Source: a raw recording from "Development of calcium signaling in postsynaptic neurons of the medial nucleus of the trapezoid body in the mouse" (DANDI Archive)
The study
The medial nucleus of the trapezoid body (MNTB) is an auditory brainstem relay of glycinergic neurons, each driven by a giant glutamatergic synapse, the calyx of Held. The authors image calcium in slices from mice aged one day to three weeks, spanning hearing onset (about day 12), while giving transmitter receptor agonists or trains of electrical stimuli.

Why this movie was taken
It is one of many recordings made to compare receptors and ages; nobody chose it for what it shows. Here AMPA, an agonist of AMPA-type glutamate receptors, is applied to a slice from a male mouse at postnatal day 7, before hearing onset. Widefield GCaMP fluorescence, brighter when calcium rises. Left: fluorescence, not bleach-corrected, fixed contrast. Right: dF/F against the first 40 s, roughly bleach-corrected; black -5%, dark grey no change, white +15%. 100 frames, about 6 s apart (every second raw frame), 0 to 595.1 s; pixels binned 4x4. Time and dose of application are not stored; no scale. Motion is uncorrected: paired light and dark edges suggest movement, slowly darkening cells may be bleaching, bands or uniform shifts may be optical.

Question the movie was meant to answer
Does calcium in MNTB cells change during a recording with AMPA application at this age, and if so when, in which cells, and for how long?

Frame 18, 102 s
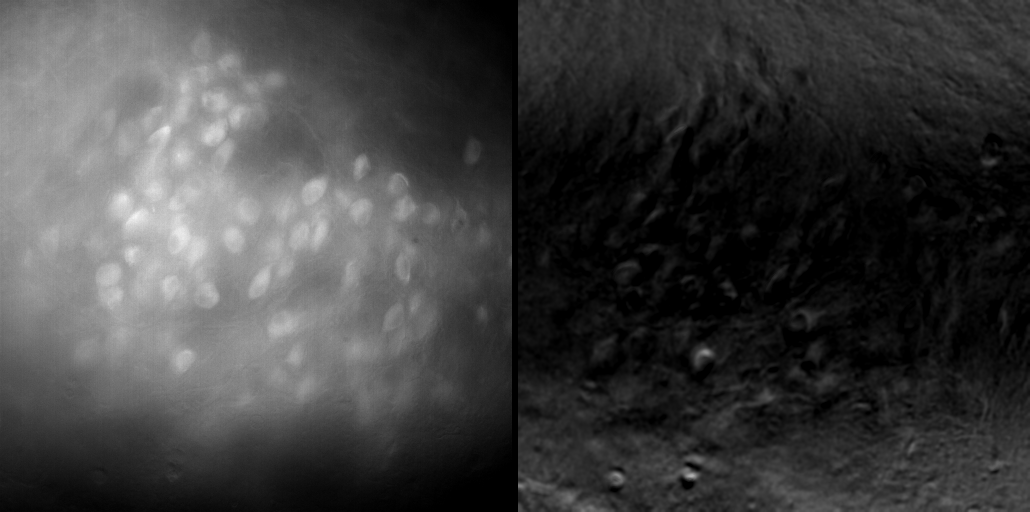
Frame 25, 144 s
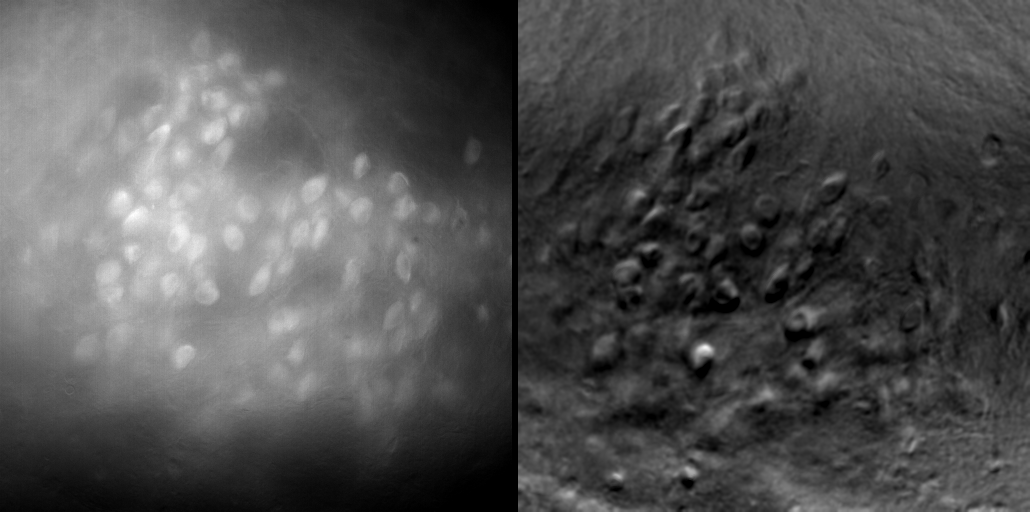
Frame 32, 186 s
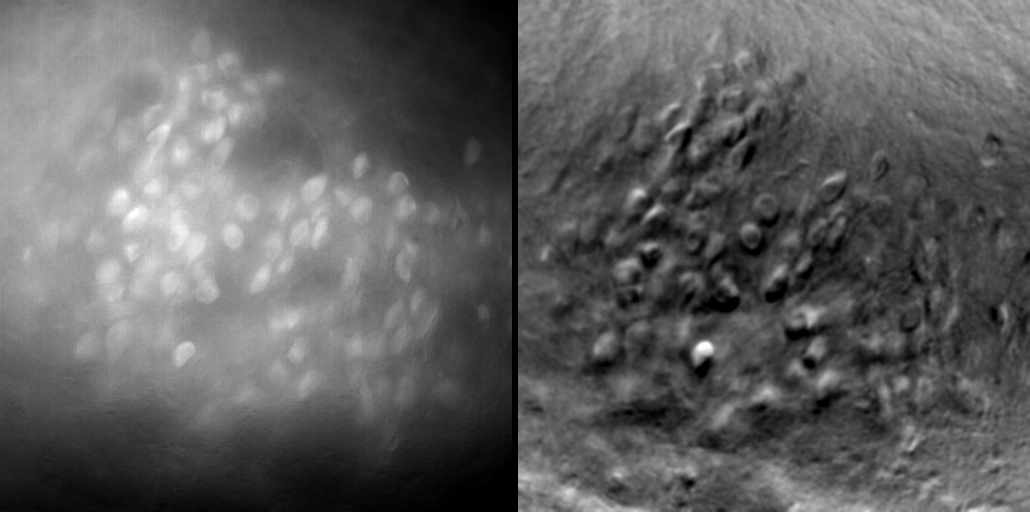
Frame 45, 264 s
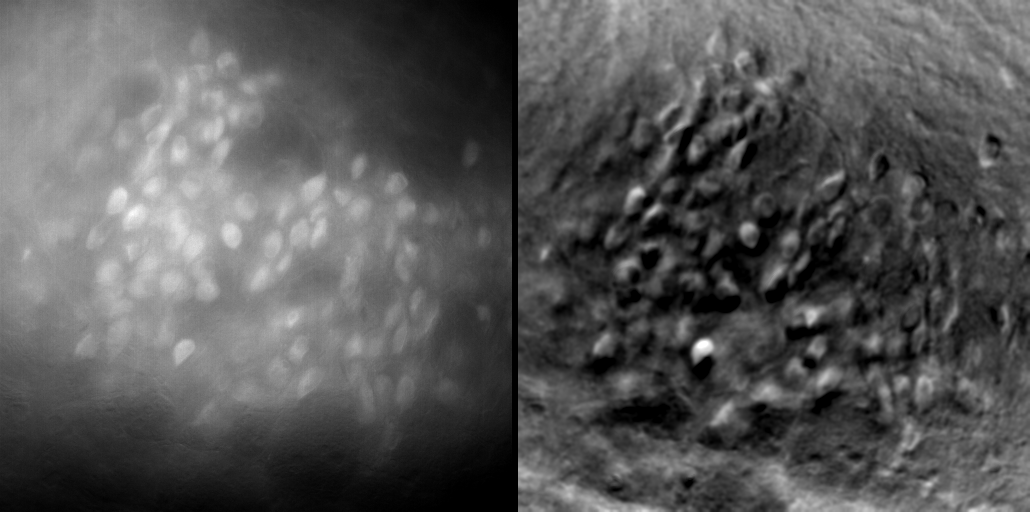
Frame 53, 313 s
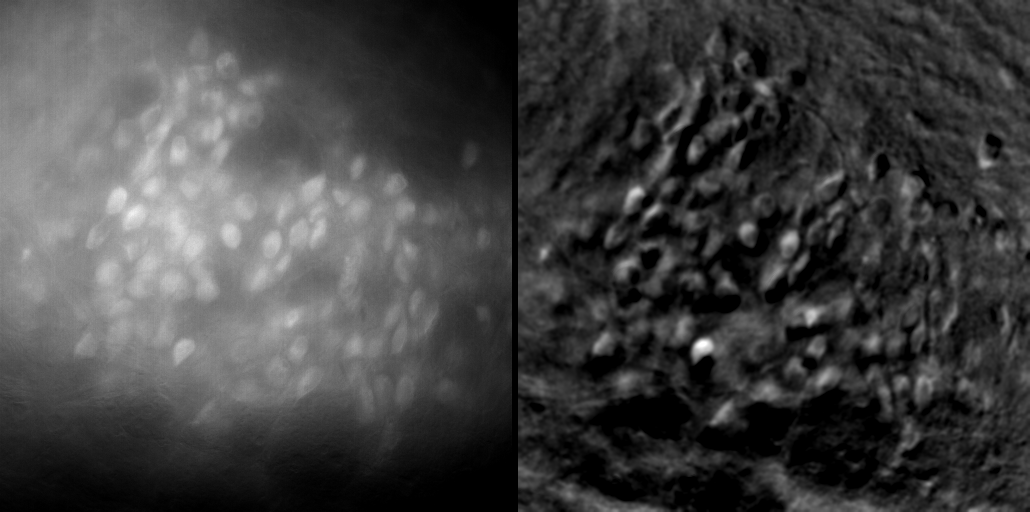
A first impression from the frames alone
Staggered, cell-by-cell calcium rises instead of a shared response to bath AMPA. Seen: individual somata brighten as whole bodies at different times between about 150 and 260 s. One jumps within a single 6 s interval (198-204 s) while neighbours stay flat, and most fade over tens of seconds to minutes. Known: a bath agonist should depolarise all cells carrying AMPA receptors, and receptors here are largely calcium-permeable before hearing onset. Inference: the spread of more than 90 s and the abrupt onsets suggest that each neuron crosses a threshold (voltage-gated channels, network release from neighbours or calyces) rather than following drug concentration in a graded way. Uneven drug access or spontaneous activity could also do it. Application time is unknown.

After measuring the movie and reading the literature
Six neurons brighten one by one under AMPA
In one slice of young mouse auditory brainstem recorded with the drug AMPA, six of about 135 measured sites brightened with calcium at separate times over about a minute and a half, and three of four other AMPA slices also showed scattered single-cell onsets, but why the cells differ in timing was not tested.

What sets the timing could not be tested here: the files hold no application times, cell depths or blocker data. What can be shown is narrower.

Six of about 135 sites in this P7 slice brighten in a step between 138 and 264 s, and these are the six neurons the first reader named, with onsets from 156 to 252 s. The clearest gains 7.3% in one 6 s interval, about 19 times the noise. Outlines hold steady, a shift explains almost none of it, and this cell's jump is present without surround correction. The weakest, at the lateral edge, fits a brightening model poorly.

Could data handling create this? Binning, 8-bit display and keeping every second frame cannot make one soma jump while its surround stays level; they limit timing to about 6 s. Subtracting surround and movie median does remove any shared rise, so it makes the response look more staggered than it is. Without surround correction, half of all somata have their largest one-frame rise at 150-174 s in one other P7 slice and 150-171 s at P13. 'Instead of a shared response' is therefore too strong; in this movie the shared rise is mixed with optical bands.

Steps at 12-138 s number 0 of 239 sites in four other AMPA movies and 1 of 135 here, then become common. A drug effect is likely, though slow early risers exist and no equally long unstimulated P7 movie was opened. Staggering repeats in 3 of 4 AMPA movies. The fourth, also P7, rises nearly together and its steps do not exceed a sign-flipped control.

Uneven drug arrival is my best guess, at about even odds. At P13 onsets sweep across the nucleus and neighbours are alike. Later cells rise more slowly at P13 and P21 even with amplitude held fixed. But there is no sweep and no likeness of neighbours at P21 or in the other staggered P7 slice, the slowing fails in that slice, and it is absent among the six cells here. Individual thresholds, perhaps through voltage-gated calcium channels, remain open and are untested.

The source paper averages 8-12 cells per slice; its Fig. 2A caption describes individual traces, and I found no discussion of onset spread. Non-simultaneous responses to agonists are known in hippocampus (PMC12839610), and slow drug entry into slices is known (PMC4045546). What is left as new is the staggering within one glycinergic population of the MNTB, useful mainly as a caution about slice averages.

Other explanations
1. Cell-intrinsic thresholds or receptor differences with uniform drug (about 30%, and may add to delivery). For: a 6 s jump; neighbours unlike in P21 and rec_16244126; about 129 of 135 sites here without a step. Against: the P13 sweep and near-synchrony in rec_16244158. Untested: blockers.
2. Network or calyx release (about 10%). For: the wave-like P13 order. Against: spread over ~100 s. Untested: TTX.
3. Spontaneous activity (about 5%). For: the 529 s event; no unstimulated P7 recording of equal length was opened, so this refuting test is missing. Against: step counts before and after 138 s.
4. Focus, motion or registration (about 5% for the six as a group; higher for (461,238), and for slow drifts in many spots). Against: checks.
5. Optical field changes explain part of the whole-field dip and rise, not single-soma steps.

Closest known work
Nearest opened: PMC12839610 (passages read). Hippocampal cultures and adult rat slices respond non-simultaneously to domoic acid, glutamate and KCl, up to tens of seconds apart; GABAergic cells with calcium-permeable kainate/AMPA receptors lead, and the delay in others needs GABA(A) receptors. Same: cell-by-cell delay to an applied agonist. Differs: two cell classes, region, agonist, age; a mechanism is tested there. Left as new: staggered onsets within GlyT2-Cre glycinergic MNTB cells under AMPA, cause untested.

PMC13679670 (source, passages read): same preparation and drug; averages, individual traces in Fig. 2A; onset spread not found in the passages read.

PMC4045546 (passages read): slow, probably depth-dependent drug equilibration in 400 um cortical slices. Differs: no cell imaging, no AMPA.

PMC8280316 (not opened; abstract only): ketamine diffusion in brain tissue.

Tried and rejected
- Trend-removing detector: in the main movie it missed three of the six cells and gave two likely false events at 108 s, so a check is used for identities and a check for counts.
- Sign-flipped control, up/down at 138-264 s: main 6/3, rec_16244126 5/0, rec_16244158 2/3, P13 19/6, P21 14/2. Downs may be decays of responders; not separated. This removed rec_16244158 as a staggered case.
- Stratified permutation for later-is-slower (0 of 5000) is not relied on: it pooled rec_16244158, whose events are not above control. The single-movie tests in a check replace it.
- Position, blur, contrast and amplitude tests are many and uncorrected.
- Shared rise: clipping spoiled the left-panel test, so the dF/F panel was used. It is concentrated on the nucleus in rec_16244158 and P13, not clearly in the main movie or P21.
- Stimulation movie: no clear evoked response, only a common jump at ~92 s, so it is no positive control, only a short no-drug comparison.
- Gamma direction uncertain; ^1.2 runs about 10-20% larger than the dF/F panel. Timing unaffected.

